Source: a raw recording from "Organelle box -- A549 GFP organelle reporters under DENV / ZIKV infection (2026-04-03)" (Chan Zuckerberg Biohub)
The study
Live A549 human lung adenocarcinoma cells, each well carrying one GFP-tagged organelle marker, are imaged in 3D every 6 h by spinning-disk confocal in two uninfected wells, one Dengue-virus well and one Zika-virus well. The collection lets a marker be compared across these conditions.

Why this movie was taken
It is one of 17 uninfected control fields for this marker (wells A4 and B4; this one is A4); no virus was added. Both grey panels show the same field. Left: GFP-tagged RPL36, a marker for ribosomes, as a maximum projection that may not span the cells' whole depth, reduced in size, gamma 0.7, contrast fixed across movies; the brightest parts can saturate. Right: label-free phase, one plane, reconstructed from brightfield. 0.352 µm per pixel. Only 4 frames, at 0, 6, 12 and 18 h after the first frame, so cells can move, divide or detach unseen in between. Bleaching, drift and focus are uncorrected. Fields of one well may overlap and are not independent replicates. The recording was not chosen for what it shows and may be uneventful.

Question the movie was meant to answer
In uninfected cells, how are the RPL36 signal, cell shape and cell coverage arranged, and do they change over 18 h?

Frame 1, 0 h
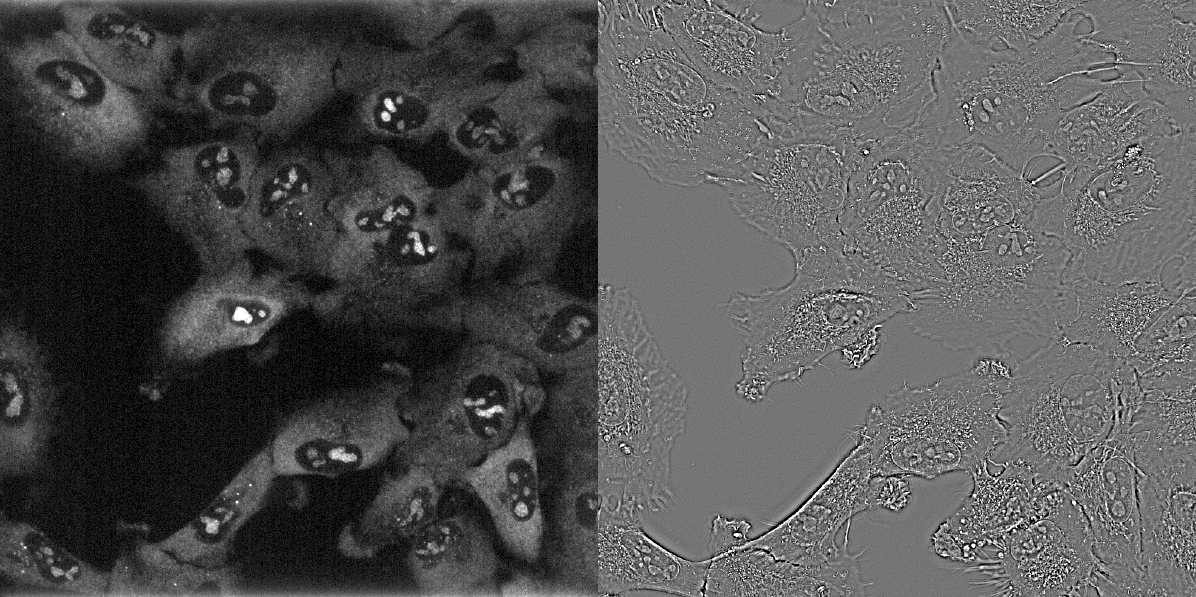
These A549 lung cancer cells are building ribosomes and using them, and GFP-RPL36 marks both ends of that route. RPL36 is a protein of the large (60S) subunit: from other work, such proteins are made in the cytoplasm, imported into the nucleus, assembled with rRNA in the nucleolus, then exported within the pre-60S particle to join translating ribosomes (shown for GFP-RPL27 in HeLa cells, PMC1885954). The frame fits this: several bright, often lobed nucleoli sit in a dark nucleoplasm, surrounded by diffuse cytoplasmic signal. The dark nucleoplasm suggests that little RPL36 resides there at any moment, though one image cannot measure transport. In phase, the same nucleoli are visible, ringed by granular, organelle-rich cytoplasm.

The cells form an incomplete sheet of flat, spread neighbours around a large cell-free gap, with thin lamellae at its margin and one taut, elongated cell below it. Signal varies between cells: a compact cell at the gap edge has the brightest nucleolus, but a wedge-shaped cell in the lower sheet matches its bright cytoplasm, so expression or thickness differs from cell to cell. A few cells hold small cytoplasmic puncta, possibly lysosomes or aggregates. No cell is clearly in mitosis, though two abutting, organelle-dense cells in the lower sheet have broken-up nucleoli among fine RPL36 speckles, perhaps after a recent division. With no virus added, the movie tests whether this arrangement holds over 18 h as cells grow, move and divide.

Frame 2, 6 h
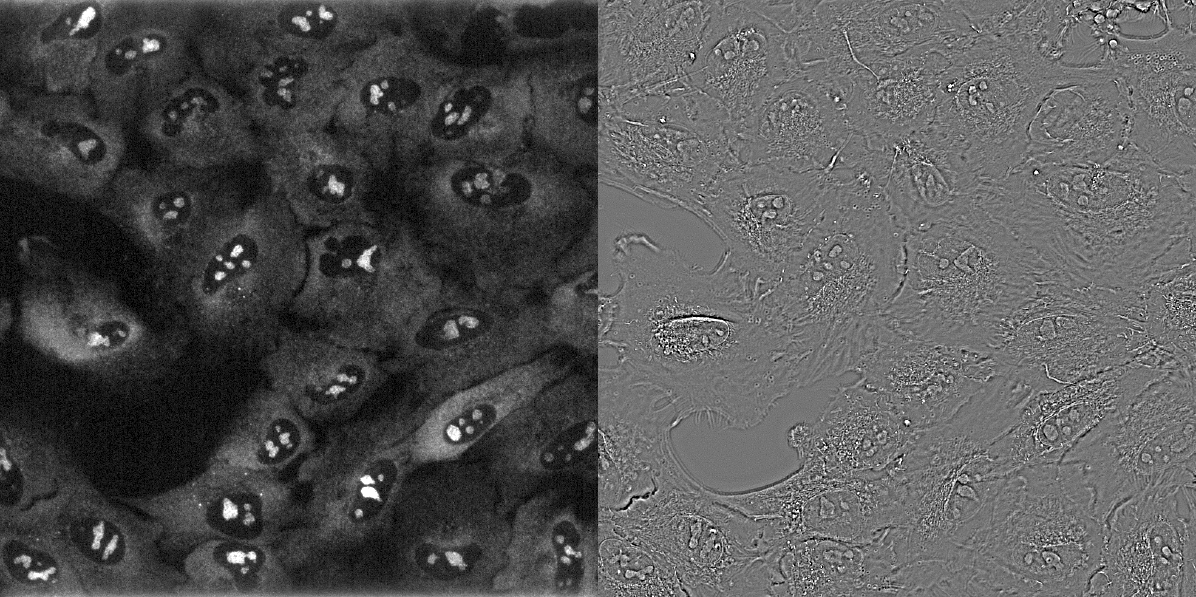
The cells are closing the gap by crawling and spreading: cell-free area falls from about 15% of the field to about 3%. In phase, one cell with a broad, ruffle-edged lamella now spans the free space, dividing it into two small pockets; the clefts among the lower cells have also filled. This lamella is nearly dark for RPL36, so the fluorescence exaggerates the remaining gap. Probably actin-driven protrusions extend into free space as thin sheets, while most ribosomes stay in the thicker cytoplasm around the nucleus. The lower pocket has a smooth, concave edge, suggesting tension between anchored cells.

Bright nucleoli, dark nucleoplasm and diffuse cytoplasm persist, so the ribosome-making arrangement survives the rearrangement. The lamella-bearing cell may be the former bright, compact one, since its nucleoli look similar. If so, its nucleus crawled about 50 µm out across the gap (some 8 µm/h), and the sheet joining it to its old neighbours trails behind it instead of reaching toward them; 6 h is too long to be sure. More nuclei are in view, through immigration, field drift or unseen divisions; no mitosis is visible. One nucleus near the centre is strikingly lobed, of unknown cause. At the upper margin, a cell mostly out of view is blebbed and retracted beside small RPL36-dark openings, so it may be dying or rounding.

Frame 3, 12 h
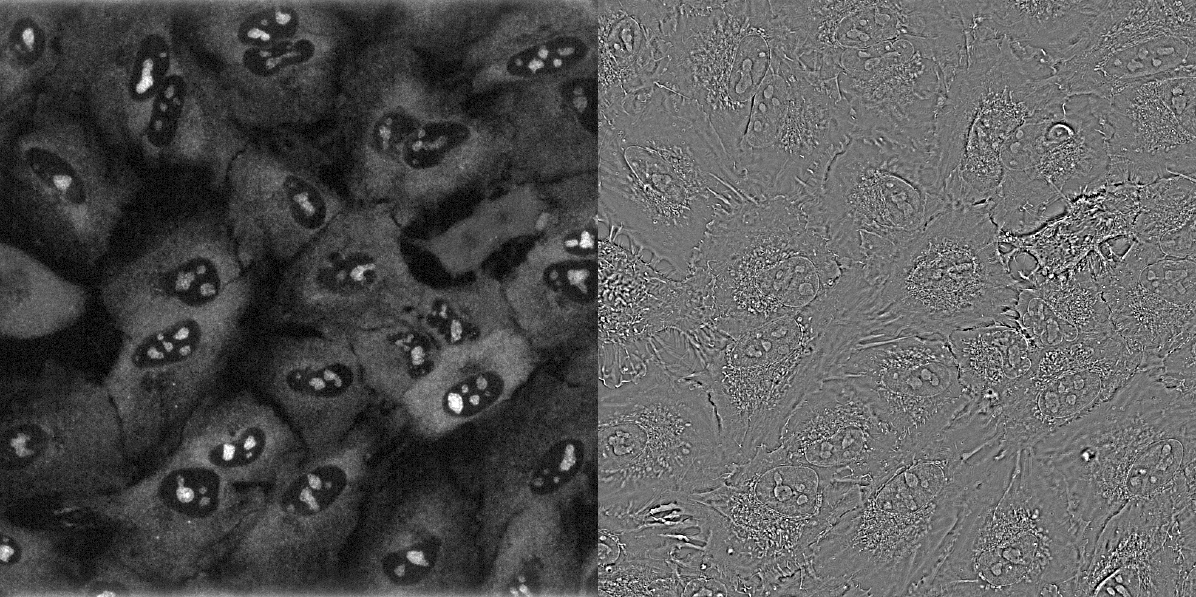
The sheet has closed its gap, partly by moving whole cell bodies and not only by extending lamellae, and at least one cell has entered mitosis. A cell recognisable by its five nucleoli and small puncta has carried its nucleus about 36 µm (roughly 6 µm/h) into ground that at 6 h held only thin, RPL36-poor lamella, with a neighbour beside it. Phase shows near-continuous coverage; the remaining RPL36-dark areas are mostly thin lamellae. The bright elongated cell has become more compact and polygonal, perhaps because its anchorage or crowding changed.

Two cells, at the left edge and right of centre, show diffuse RPL36 without nucleoli or a dark nucleus. In the left one, phase shows a cluster of short, worm-like rods where RPL36 is slightly reduced: these are most likely condensed chromosomes, with nuclear envelope and nucleoli dismantled so that ribosomes mix through the cell. The right one has pulled back from its neighbours, leaving clefts and tethers. From other work, cells entering mitosis lose focal adhesions, retract their margins and stay tied down by retraction fibres (PMC9106588), so it is probably dividing too. Two small RPL36-poor spots about 14 µm apart could be its spindle poles or separating chromosomes, but a contracted or dying cell is not excluded. Two small adjacent nuclei below it may be new daughters.

Elsewhere, nucleolar RPL36 persists. The lobed nucleus also persists, so its shape was not a brief distortion.

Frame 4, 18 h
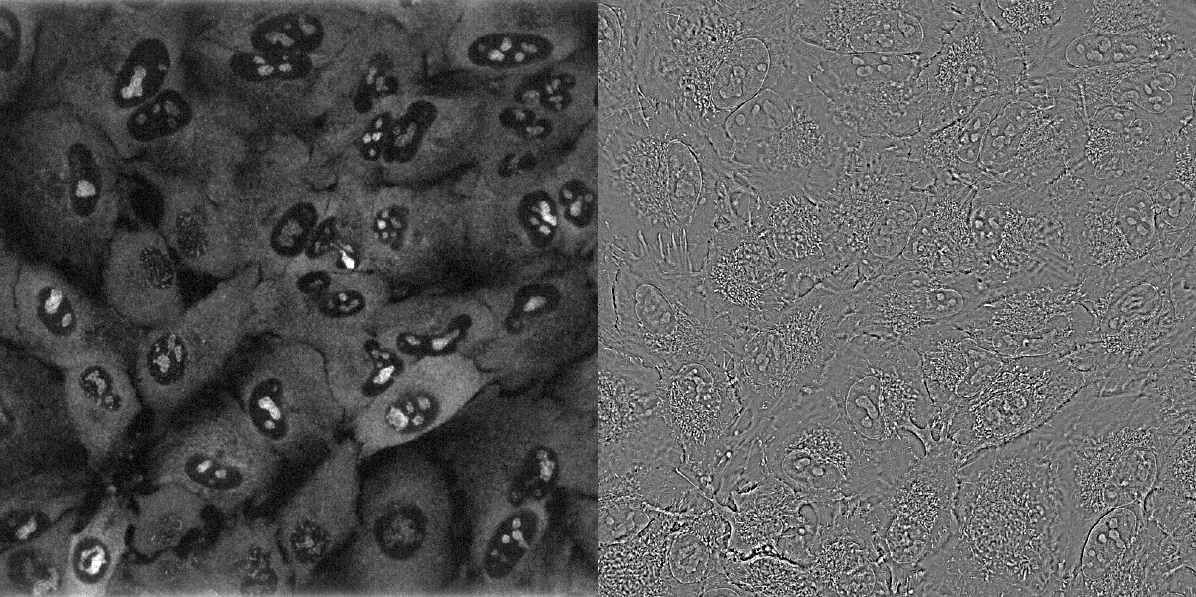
The sheet is becoming more crowded, and division has probably contributed. About 40 nuclei are now visible against about 30 at 12 h, several in close pairs, although drift or immigration could add some. Where the left-edge cell was in mitosis, two neighbours with nucleoli now lie nearby, as expected if its daughters rebuilt them; their identity is unproven. The contracted cell is no longer recognisable, and its clefts are filled by spread cells, as expected if it divided and its daughters re-spread, though replacement also fits. In the lower left, another cell has pulled back from its neighbours, and two very faint nuclei face each other about 15 µm apart across its cleft, perhaps a division just finishing.

Several nuclei, in the left-centre and lower field, now hold RPL36 as fine speckles or a faint mesh rather than large bright nucleoli. The two in the left-centre are a matched, adjacent pair. Their nucleoplasm is as dark as in ordinary nuclei, yet no spot in them exceeds the cytoplasm. That favours sister nuclei in early G1, because from other work nucleoli reform through small prenucleolar bodies from telophase into G1 (PMC9576876). Partial capture by the projection remains possible, especially for the fainter nuclei in the lower field.

The brightest cell has stretched between pointed ends, and its largest nucleolus is dimmer and less sharply edged, perhaps from focus. The lobed nucleus appears more distorted, with a thin RPL36 strand leading to a very bright nucleolus. Most other cells retain the nucleolus–cytoplasm arrangement.

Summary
A549 cells make ribosomes in nucleoli and use them in the cytoplasm, and GFP-RPL36 marks both sites. From other work on related proteins, newly made ribosomal proteins enter the nucleus and concentrate in nucleoli; part leaves in pre-60S particles and unassembled surplus is degraded in the nucleus (PMC1885954). Bright nucleoli, dark nucleoplasm and diffuse cytoplasm persist in most cells throughout, which fits continued production, although the images show location, not rate.

Meanwhile the cells turn an open sheet into a crowded one. At 0 h a large gap separates them. By 6 h a cell with a broad, RPL36-poor lamella spans it, leaving two pockets. By 12 h cell bodies have followed, one by about 36 µm, and phase shows near-continuous cover. Around 20 nuclei at 0 h become about 30 at 12 h and 40 at 18 h; division probably contributes, and drift or immigration could add cells.

At 12 h two cells lack nucleoli. One shows chromosome-like rods in phase and is very probably in mitosis; the other, angular and retracted, probably is too. At 18 h neither is recognisable, and several nuclei, including a matched neighbouring pair, show speckled or mesh-like RPL36.

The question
The movie answers this partly. RPL36 is concentrated in nucleoli, low in nucleoplasm and diffuse in cytoplasm, fading in thin lamellae; this holds in most cells in all four frames, with exceptions at 0 h (a pair with broken-up nucleoli), 12 h (two cells) and 18 h (speckled nuclei). Coverage clearly rises: in phase, cell-free area is about 15% of the field at 0 h, 3% at 6 h and almost none by 12 h. Shapes change from widely spread cells with free margins toward closely fitted ones, with some elongated or compact cells remaining. Three other uninfected fields, two from the second well, also fill in.

Whether total RPL36 per cell changes is not answered, because projection depth, focus, bleaching and saturation are uncontrolled. The typical cytoplasmic signal around nuclei stays nearly level, so the brighter field at later times mainly reflects more cells. Six-hour gaps also hide most divisions and cell identities, and this is one field.

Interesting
1. Several nuclei at 18 h carry RPL36 as speckles or mesh. They could be early G1 nuclei rebuilding nucleoli, stressed nucleoli, or nuclei the projection only grazes. The clearest two are neighbours, alike, and as dark in the nucleoplasm as ordinary nuclei, which favours sisters after division; fainter ones may be grazed. Similar nuclei occur in other uninfected fields. Confidence is moderate for the pair and low for the rest. Full z-stacks, imaging every 10 minutes and a fibrillarin or NPM1 marker would separate these.

2. A lobed nucleus near the centre at 6 h probably persists to 18 h, when it looks more distorted, with an RPL36 strand leading to a very bright nucleolus. This could reflect a lamina defect, a segregation error or squeezing by neighbours. The shape is clear; its cause and continuity are uncertain, because another two-lobed nucleus lies close by at 18 h. Lamin staining, a DNA dye and tracking would test it.

3. One cell stays brighter than its neighbours at 6, 12 and 18 h while its shape changes from elongated to polygonal to pointed; a bright, wedge-shaped cell with a similar set of nucleoli nearby at 0 h may be the same one. Stable reporter expression is therefore likelier than thickness alone, with moderate confidence. Volume-corrected GFP, compared with endogenous RPL36 and rRNA synthesis, would show whether it makes more ribosomes.

